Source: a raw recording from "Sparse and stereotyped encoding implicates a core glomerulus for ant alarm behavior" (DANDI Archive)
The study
The authors image odour-evoked calcium signals in the antennal lobe, the first smell centre of the brain, in living clonal raider ants (Ooceraea biroi). They ask how alarm pheromones are represented across glomeruli and how alike this is between individuals.

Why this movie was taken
It is one of many recordings in the unilateral alarm pheromone set, in which ants receive different odours; paraffin oil is the negative control. Here a 92-99-day-old worker receives 48% 6-methyl-5-hepten-2-one from 2.3 to 7.3 s. Olfactory sensory neurons express GCaMP6s (ObirOrco-QF2, 15xQUAS-GCaMP6s), brighter when calcium rises. Two-photon imaging of the right lobe; up is lateral, right anterior, though the picture may be rotated or mirrored. 40 volumes, about 1.2 s apart, 0-47.18 s; 0.385 µm per pixel. Left: fluorescence, maximum projection of 8 planes (35-140 µm deep, 15 µm apart), dim planes brightened. Right: largest dF/F among the planes against the first two volumes, black 0% or less to white +152%. Depth is lost, falls are hidden, and tissue movement or depth drift can cause speckle, patches or bright edges. Sideways shifts were cancelled; bleaching was not corrected.

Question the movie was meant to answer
Does calcium in the sensory axons change around this odour stimulus and, if so, where, when and for how long?

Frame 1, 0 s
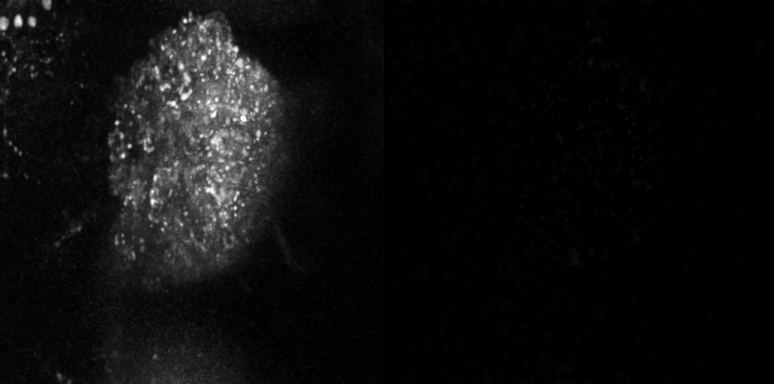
The antennal lobe at rest, before any odour, is packed with axons of olfactory sensory neurons whose cell bodies lie out in the antenna. In ants, as in other insects, neurons that express the same odorant receptor generally converge on one glomerulus, where they synapse onto projection neurons and local interneurons. Each receptor works with the co-receptor Orco as an odour-gated cation channel. Odour binding depolarises the neuron, spikes travel to the lobe, and calcium enters the axon terminals and drives transmitter release. GCaMP6s in Orco-positive neurons therefore reports this sensory input, not the output of the lobe's own neurons.

The experiment asks which glomeruli this ketone, an ant alarm pheromone, recruits when it arrives at 2.3 s, and for how long.

Resting GCaMP6s already outlines the lobe as a dense neuropil of fine puncta, short loops and rounded clusters, probably axon swellings and terminals around and within glomeruli. Brighter spots may hold more reporter or more resting calcium, so brightness alone does not mean activity. The sparse beaded processes and row of bright bodies outside the lobe are of uncertain identity. The dF/F map is almost empty, as it must be, since this volume is half of its own baseline; it cannot exclude steady spontaneous firing.

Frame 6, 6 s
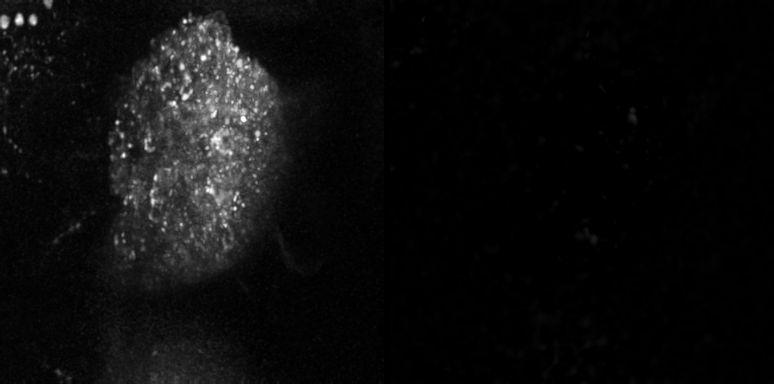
Nearly four seconds into the ketone puff, the sensory axons show no lobe-wide calcium rise; any response so far is weak and confined to a few small spots. One cluster near the lobe's nominally medial end appears in the dF/F map after odour onset, is clearest at 5 s and is already fading. A second spot near the nominally anterior edge is clearest now.

Receptor-driven calcium entry into a few terminals could give the first, but a true input should grow while the puff lasts, and this one reached under a fifth above baseline before slipping back. The anterior spot already flickered at 2-4 s, as the valve was opening, and lies near a very bright punctum, so slight depth drift could mimic it. I would call both weak candidates.

Most of the neuropil keeps its resting pattern and looks about a tenth dimmer, probably from bleaching or drift, which could mask small rises. Most Orco-positive inputs therefore show no detectable recruitment yet.

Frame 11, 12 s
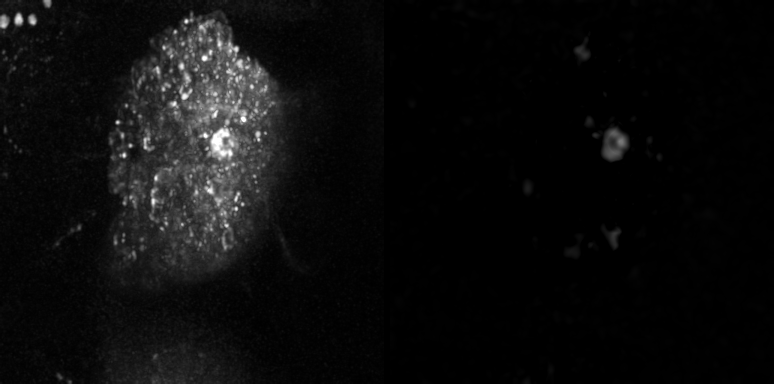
One glomerulus's sensory axons are now clearly responding, with GCaMP6s calcium climbing after the odour valve has closed. A ring appears around 7 s, fills in and brightens in every later volume to about half the dF/F scale, and the same cluster brightens by about half in raw fluorescence while the lobe around it does not. Depth drift is therefore an unlikely cause. Sensory terminals lying mainly in the glomerular rim, as in honeybees, could explain the dimmer core.

Slow indicator decay could prolong a signal but would not keep raising it for nearly five seconds. Receptors are probably still driven by lingering or late-arriving ketone, with calcium accumulating in the terminals.

A Y-shaped medial patch also strengthens from 10-11 s, and its loop of axons brightens in raw fluorescence by about a quarter relative to the lobe, so it is probably a second, weaker input. A lateral patch seen from 8 s peaks near 10 s and is already fading, without raw brightening, and is less convincing. Neither 6 s candidate held up: the anterior spot faded after 10 s, and the medial one sits beside the Y-shaped patch, not on it. Most other glomeruli remain unrecruited at this sensitivity, so the input is sparse.

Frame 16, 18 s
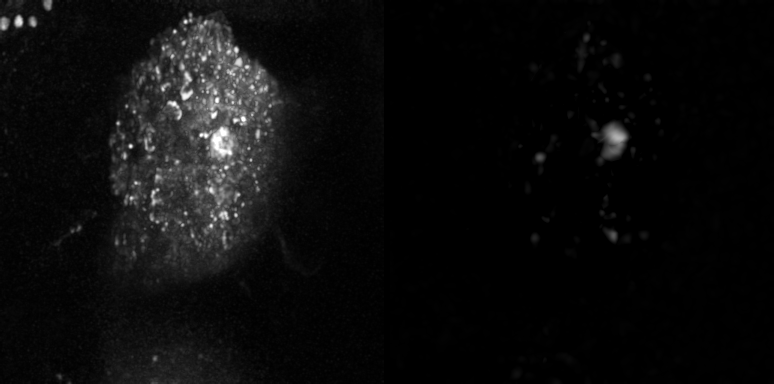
The responding glomerulus's sensory terminals still show raised GCaMP6s almost 11 s after the odour valve closed, longer than indicator decay alone should sustain. Ketone lingering around the antenna or slowly leaving the receptors could keep the axons firing; slow calcium clearance could add to this.

The pattern has changed, however. The ring's dim core fills by 13 s, and from 15 s its lateral part brightens most, to about two-thirds of the dF/F scale, leaving a dimmer medial part. Those terminals may be accumulating more calcium, or a neighbouring glomerulus at another depth may be joining in. But raw fluorescence of the cluster hardly rises, while specks spread across the lobe and nearby loops sharpen, so depth drift probably contributes. The response itself stands; its late growth is less secure.

The lateral patch breaks up, which weakens it as a separate input. The Y-shaped medial patch contracts to a compact spot, but that spot is at its strongest, a third of the scale, and its raw loop remains clearly brighter relative to the lobe than at rest. Another trial of this ketone in the same ant lights a weak patch at the matching place, so a second, weaker recruited glomerulus is likely.

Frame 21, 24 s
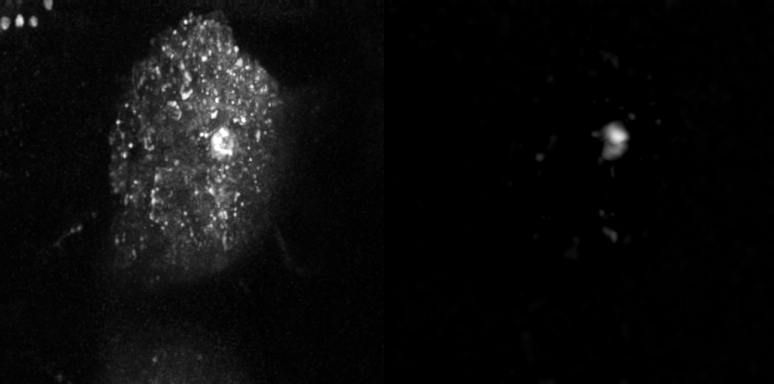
The responding glomerulus's sensory terminals still hold high calcium almost 17 s after the odour valve closed, with no sign of recovery. After a brief dip at 19 s, GCaMP6s in their lateral part stays above its 18 s level from 21 s on, reaching nearly nine-tenths of the dF/F scale, while the medial part barely changes.

This growing contrast could mean that the two parts have different drive or calcium clearance, either as regions of one glomerulus or as two neighbours overlapping in projection. Specks across the lobe thin out as the lateral part brightens, and raw fluorescence there has gained about a tenth relative to the lobe, so the late growth is firmer than I judged at 18 s. The raw gain is far smaller than the dF/F gain, however, so local depth drift may still inflate it.

Ketone persisting at the antenna after this concentrated dose could sustain firing; afterdischarge or slow calcium removal are alternatives that calcium imaging alone cannot separate. The weaker medial site dims from its 18 s peak but remains above baseline, while the spot posterior to the cluster fades. No further glomerulus is recruited, so the detectable input remains sparse.

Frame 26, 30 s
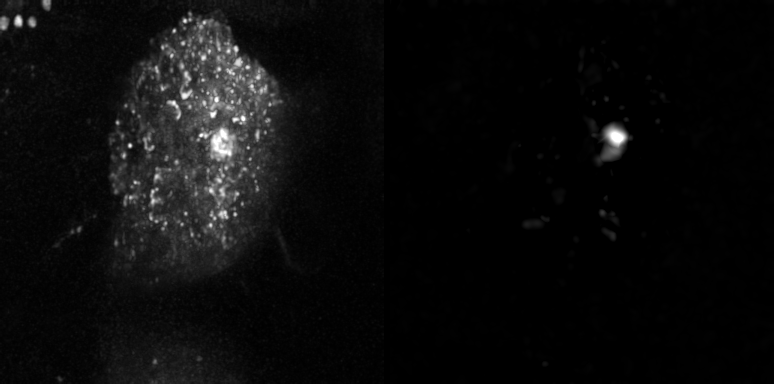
The lateral terminals of the responding glomerulus still carry rising calcium about 23 s after the odour valve closed. GCaMP6s there reaches the top of the dF/F scale by 27-28 s, dips slightly at 29 s and is back by 30 s, so a plateau is likely but its true height may be clipped. The medial part stays at less than half that level. Regions or neighbouring glomeruli with different drive could explain this, but in another trial of the same ketone in this ant the medial part led instead, so the sampled depth may shape the contrast.

Ketone clinging to the antenna could maintain firing, but sensory neurons usually adapt to steady odour, so such prolonged growth is hard to attribute to the receptors alone. Specks return across the lobe from 27 s, and the cluster's raw ring fills and becomes mottled without brightening overall, so depth drift probably inflates the late rise. It is unlikely to be the whole cause, because the lateral part itself gains a little more raw fluorescence while the lobe around it fades.

The weaker medial site sinks further but is still traceable. Another faint medial patch, present from 27-28 s, appears among the specks and is too late and weak to count as another recruited glomerulus.

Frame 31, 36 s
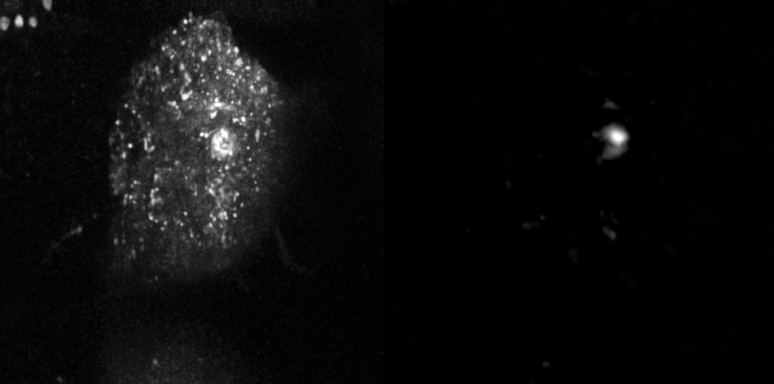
A separate patch of sensory axons just lateral to the cluster abruptly gains calcium, while the responding glomerulus itself sits on a plateau nearly 29 s after the odour valve closed. At 33 s this cap-shaped patch, faintly visible before, brightens by about half in raw fluorescence within one volume, climbs a little further at 34 s and is dimming slowly by 36 s. The puncta around it keep their shapes and places, so the fast rise and slow fall are better explained by a calcium transient in a neighbouring glomerulus than by drift. So long after the puff it is probably spontaneous firing rather than a response to the ketone, although late drive cannot be excluded.

In the main glomerulus, GCaMP6s in the lateral part still reaches the top of the dF/F scale. Its saturated core shrinks at 34 and 36 s but widens at 35 s, and raw fluorescence there holds steady relative to the lobe, so this looks like small depth changes rather than recovery. The medial part slips slightly, about as bleaching would make it. Influx and clearance are therefore probably near balance.

The weaker medial site remains faintly above baseline and the other faint medial patches mostly fade.

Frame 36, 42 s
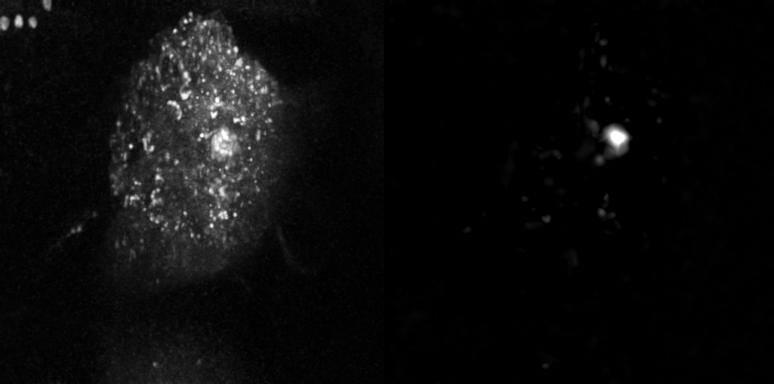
The responding glomerulus's sensory terminals still show no recovery almost 35 s after the odour valve closed. GCaMP6s in the lateral part strengthens again from 39 s, and the area at the top of the dF/F scale is clearly larger by 42 s, with a raw gain of about a tenth there. The medial part stays well below it and dims slightly if anything.

Sustained firing driven by residual ketone, or slow calcium removal, could explain the persistence. The second fits less well with the neighbouring cap-shaped patch, which loses more than half of its raw rise within about 6 s of its peak: some sensory terminals here clear calcium, and the indicator follows, far faster than this plateau lasts. A second rise without new odour is harder to explain. Specks and streaks return across the lobe as the core grows, and the raw ring as a whole does not brighten, so depth drift probably contributes to it.

The weaker medial site has sunk to near baseline in the dF/F map, so its response, unlike the main one, appears to be ending, although bleaching hides part of what remains. A faint patch just posterior to the cluster, seen from 38-39 s, comes with the specks and is suspect. The main glomerulus is now the only strong sustained input.

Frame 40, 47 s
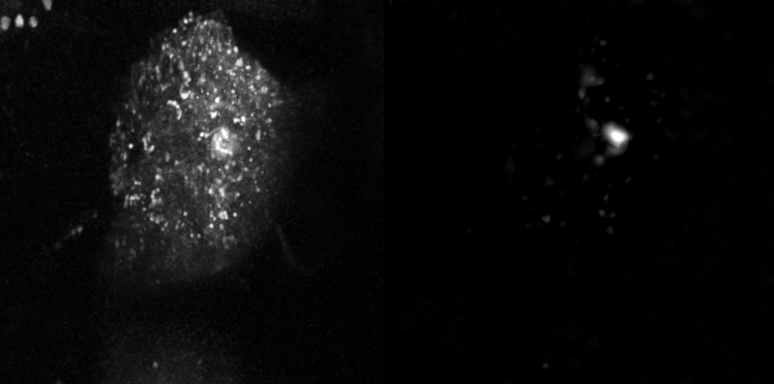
The responding glomerulus's sensory terminals remain strongly loaded with calcium when the recording ends, almost 40 s after the odour valve closed, so the response outlasts the movie. GCaMP6s in the lateral part still reaches the top of the dF/F scale, but its saturated core fluctuates and is smaller at 47 s than at 42 s. The medial part has fallen to about half its 22 s level, much of which lobe-wide dimming could explain. The raw ring also shows a darker centre again. This could be slight calcium clearance, but the core has shrunk and regrown before, so drift is as likely and recovery cannot be claimed.

The cap-shaped patch lateral to the cluster has returned almost to its raw level before the 33 s jump, completing its transient. A faint patch lateral and posterior to the cluster emerges from 44-45 s and persists to the end. With only a small raw change and specks still present, drift probably explains it better than late recruitment.

Overall, this ketone presentation coincides with a sparse input: one strong, sustained site, one weaker and shorter medial site, and an isolated late transient probably unrelated to the odour. Lingering ketone and afterdischarge remain unresolved; slow calcium removal alone seems less likely. Without the paraffin oil trial here, a response to the puff itself is not excluded.

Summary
Olfactory sensory axons bring odour signals from the antenna to the antennal lobe's glomeruli. GCaMP6s reports calcium in those axons, and therefore sensory input rather than lobe output. At 0 s the lobe showed only its resting pattern of puncta and loops. At 6 s, late in the ketone puff, only weak candidate spots had appeared, and neither held up. Around 7 s, near valve closing, one glomerulus-sized cluster of terminals began to respond as a ring. By 12 s it had reached about half the dF/F scale and stood out in raw fluorescence too. From 15 s its lateral part pulled ahead, reaching nearly nine-tenths of the scale at 24 s and the top by 27-28 s, with a smaller raw gain in the same direction. The medial part stayed much dimmer. The lateral signal then fluctuated around a high plateau, partly with depth drift, and remained strong at 47 s. A second, weaker site near the lobe's medial end probably responded from 10-11 s, peaked near 18 s and sank towards baseline by 42 s. At 33 s a cap-shaped patch beside the main cluster brightened abruptly and decayed over about 14 s, probably a spontaneous transient. Other patches came and went among specks.

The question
The movie answers this largely. Calcium rises strongly in sensory axons at one compact site from about 7 s until the end, and probably weakly at a medial site from 10-11 s to about 36-40 s. The 0 and 12 s frames show the change best, because raw fluorescence and dF/F agree; 24, 36 and 47 s show persistence. Bleaching would lower the signal, so it cannot explain the rise. The late amplitude is uncertain, since dF/F reaches the top of the scale and drift contributes. The slow rise and persistence are not peculiar to this trial: a repeat in the same ant and recordings from two other ants given this ketone show one dominant cluster starting at about 8-11 s and still raised at the end. In a 4-methyl-3-heptanol trial of this ant the corresponding cluster starts bright and only fades. Sparse alarm-pheromone input also fits later work in this species (PMC11265976). The end of the response was not recorded, weak inputs and inhibition could be missed, and no paraffin oil control was seen.

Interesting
1. The secure response begins almost 5 s after valve opening, close to its closing. The repeats are at least as late, so slow odour delivery is a likely cause; a later study from this laboratory reports a 3 s delay in redirecting the stimulus air (PMC11265976), though whether the times here include one is unknown. Slow recruitment or an offset response remain possible. Measuring odour arrival with a photoionisation detector, and varying puff length during faster imaging, would separate them.

2. The main terminals stay loaded for almost 40 s after closing, while the neighbouring transient lost more than half its rise within about 6 s of its peak. Continued drive, from lingering ketone or afterdischarge, therefore seems likelier than slow calcium removal alone, unless these terminals clear calcium unusually slowly. Persistence is secure, the late growth probably partly real. Antennal recordings would reveal continued firing; flushing the antenna with clean air and lowering the dose would test for residual ketone. A structural reference label would control for drift.

3. An early ring gives way to unequal lateral and medial parts. This could mean regional differences in drive or calcium clearance, two adjoining glomeruli, or simply the depths sampled, because in the repeat trial the medial part was the brighter one. Finer depth sampling and a synaptic counterstain to draw glomerular borders would test it.

